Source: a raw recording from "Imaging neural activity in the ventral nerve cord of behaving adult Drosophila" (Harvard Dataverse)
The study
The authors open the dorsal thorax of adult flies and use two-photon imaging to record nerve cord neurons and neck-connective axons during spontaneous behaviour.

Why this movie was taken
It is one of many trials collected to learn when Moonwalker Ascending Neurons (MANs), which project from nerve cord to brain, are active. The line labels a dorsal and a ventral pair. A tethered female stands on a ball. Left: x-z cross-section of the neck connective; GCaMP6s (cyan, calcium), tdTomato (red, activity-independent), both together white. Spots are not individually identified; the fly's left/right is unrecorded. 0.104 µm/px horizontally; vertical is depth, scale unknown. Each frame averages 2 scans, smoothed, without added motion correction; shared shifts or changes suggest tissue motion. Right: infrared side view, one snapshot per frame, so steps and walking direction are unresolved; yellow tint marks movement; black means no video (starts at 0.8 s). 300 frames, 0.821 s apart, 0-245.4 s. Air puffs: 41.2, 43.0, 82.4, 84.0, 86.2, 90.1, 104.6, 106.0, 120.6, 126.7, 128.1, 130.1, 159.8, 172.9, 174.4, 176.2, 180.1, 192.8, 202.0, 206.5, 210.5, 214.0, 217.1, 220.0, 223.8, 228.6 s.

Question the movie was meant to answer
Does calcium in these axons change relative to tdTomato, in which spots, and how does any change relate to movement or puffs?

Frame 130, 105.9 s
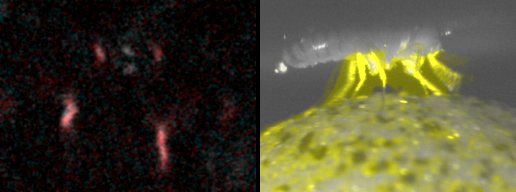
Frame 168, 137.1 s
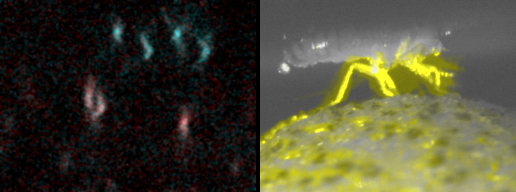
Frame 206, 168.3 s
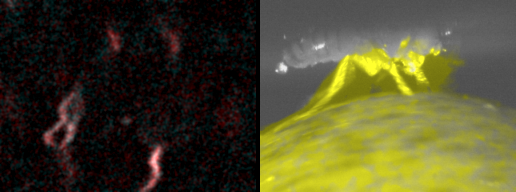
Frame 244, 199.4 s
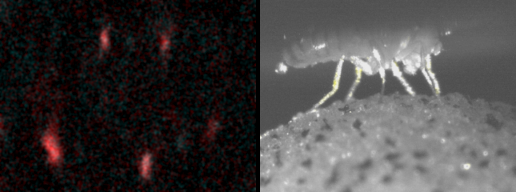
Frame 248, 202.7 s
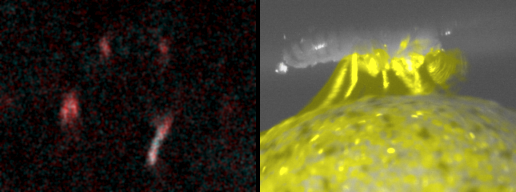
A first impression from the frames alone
The two deeper axons may be left-right partners that fire independently while the shallow pair is locked. Seen: the lateral axon is GCaMP6s-rich with the deep axon low at 111-119 s; the deep axon is GCaMP6s-rich with the lateral axon low at 147, 189, 207-211 and 224-227 s; at 238 s they change in opposite directions. The two lie on opposite sides below the flanking pair. Established: the line labels one dorsal and one ventral pair. Inference: if these are the left and right ventral neurons, the ventral pair carries side-specific information (turning, asymmetric leg load or one-sided bracing) while the dorsal pair carries a common signal. That division of labour is not explained by the background.

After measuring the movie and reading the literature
Deeper nerve pair active separately; shallow pair locked
In one fly, two shallow nerve fibres running from the nerve cord to the brain always lit up together (6 of 6 events) while two deeper fibres peaked together no more than chance predicts (4 of 10); a second fly showed the deeper two partly linked, and what each one signals was not established.

The tests that would settle the interpretation, tracing the axons to their cell bodies and relating their difference to signed turning or two-sided leg movement, cannot be run on these files. What follows supports the observation, not its meaning.

Moonwalker ascending neurons carry signals from the fly's nerve cord to its brain. The source paper states that this line labels a dorsal and a ventral pair and analyses the dorsal pair, whose two members rise together (r 0.96) when the fly pushes down with all six legs. The first reader noticed that the two deeper axons seemed to act separately.

They do in this trial. Using calcium relative to the red label, the shallow pair correlated at 0.96 and the deeper two at -0.10. All 6 dorsal events coincided; 4 of 10 deeper-axon peaks did, within the chance range of 1-5. At 9 of 20 deeper peaks the partner was in the lowest quarter of its range, against 0 of 12 dorsal peaks. Four pixel selections agree, as do moving and still periods. Two scans averaged per frame, smoothing and clipping affect all four axons and left the dorsal pair locked, so they are unlikely causes, although clipping makes peak heights and decays unreliable. This is independence, not alternation: the negative lagged correlation is not significant (p 0.096). Several examples were overstated: at 211 s both axons were raised, and at 238 s the deep one was nearly flat.

It repeats only in part. In both trials of a second fly the deeper pair is far less coupled than the dorsal (0.12 and 0.26 against 0.93 and 0.94; partner low at 3 of 20 and 9 of 20 peaks against 0 of 22 and 0 of 23). But smoothing raises the coupling to 0.38 and 0.53, beyond chance, and one axon there is weak. So weaker locking holds in 3 of 3 trials from 2 flies; full independence in 1 of 3. A third fly is not testable.

Geometry and the paper's description make ventral homologues likely, not shown. Both deeper axons follow movement amount, but their difference does not. The difference showed no link to a crude sideways-motion proxy that was never validated on turns, and no axon responded to puffs on average. Two rests with high deep-axon calcium share a hind-leg stance; other rests contradict a rule.

The nearest paper opened, a later screen from the same laboratory, already reports synchronous walk-related and asynchronous turn-related ascending pairs and included this line. What remains is a new case of that kind, with unknown meaning. Its unseen tables may hold these axons.

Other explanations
1. Not homologues: one or both are other axons or different types. About 0.3. FOR: asymmetric position, unequal expression. AGAINST: one per side, similar arrangement in 2 flies, one ventral pair stated.
2. Motion, focus, masking or the movie's processing. About 0.03. FOR: large motion and spot doubling (each frame averages 2 scans). AGAINST: four masks agree, ratio independent of red, dorsal pair gives 0.96 in the same frames, imbalance persists at rest.
3. Only low signal. About 0.05 in the main movie (agreement 0.89 VL, 0.84 VR); a real contributor in fly 4.
4. Alternation or mutual inhibition. About 0.05. FOR: slightly negative r. AGAINST: inside the null, lag test p 0.096, 4 of 10 peaks coincide, positive in fly 4.
5. Shared movement signal with different gain or noise. About 0.2. FOR: both track movement amount; fly 4 coupling. AGAINST: 9 of 20 main-movie peaks have the partner low; no positive lagged correlation within 10 s.
6. Difference codes turning. About 0.2; no valid test possible here. FOR: turn ANs and DNa01 in print. AGAINST: null in the crude proxy.
(1, 5 and 6 are not mutually exclusive.)

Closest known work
Nearest: PMC10076225 (opened; Chen et al. 2023), an ascending-neuron screen from the same laboratory that includes MAN split-GAL4. Same: some ascending pairs are synchronous (walk ANs, bilateral innervation), others asynchronous (turn ANs SS51046, unilateral; their difference predicted by ball roll, Fig. 5h-l, Extended Data Fig. 9). Differs: other lines; passages read name MANs only for pushing and backward walking and no ventral pair. Its tables and extended data were not seen, so ventral MAN ROIs may be plotted there.

PMC6197219 (opened): same data and line. Same: dorsal pair locked. Differs: ventral pair not analysed in the passages read; DNa01 descending pair (r 0.53) is a functional parallel.

Left as new: only that the two deeper axons in this line are much less coupled than the dorsal pair, in 3 trials of 2 flies, without a known meaning.

PMC8665017, PMC7752136, PMC13009157 (found, not opened): leg position or limit sensing, relevant only to the posture lead.

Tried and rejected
- Could processing have produced it? The movie averages 2 scans per frame (doubling spots), smooths, clips and applies gamma. These act on all four axons alike and the dorsal pair still gives 0.96, so they are unlikely to create the uncoupling; but clipping distorts VL/VR peak heights and decay times, and 0.8 s sampling hides faster coordination. The frame excerpt exaggerated contrast (at 211 and 238 s); whole-movie counts, not excerpts, carry the claim.
- Motion, mask and brightness explanations: rejected.
- Alternation: not supported.
- Puff-evoked change in any axon: none on average.
- VL-VR against movement amount: none.
- Ball-streak measures against VL-VR: null in the main movie, scattered values in fly 4, unvalidated.
- Rest-posture gallery: suggestive only, counter-examples.
- One split-half run returned nothing, replaced by odd/even-frame agreement.
- Fly 1: only two main axons visible.

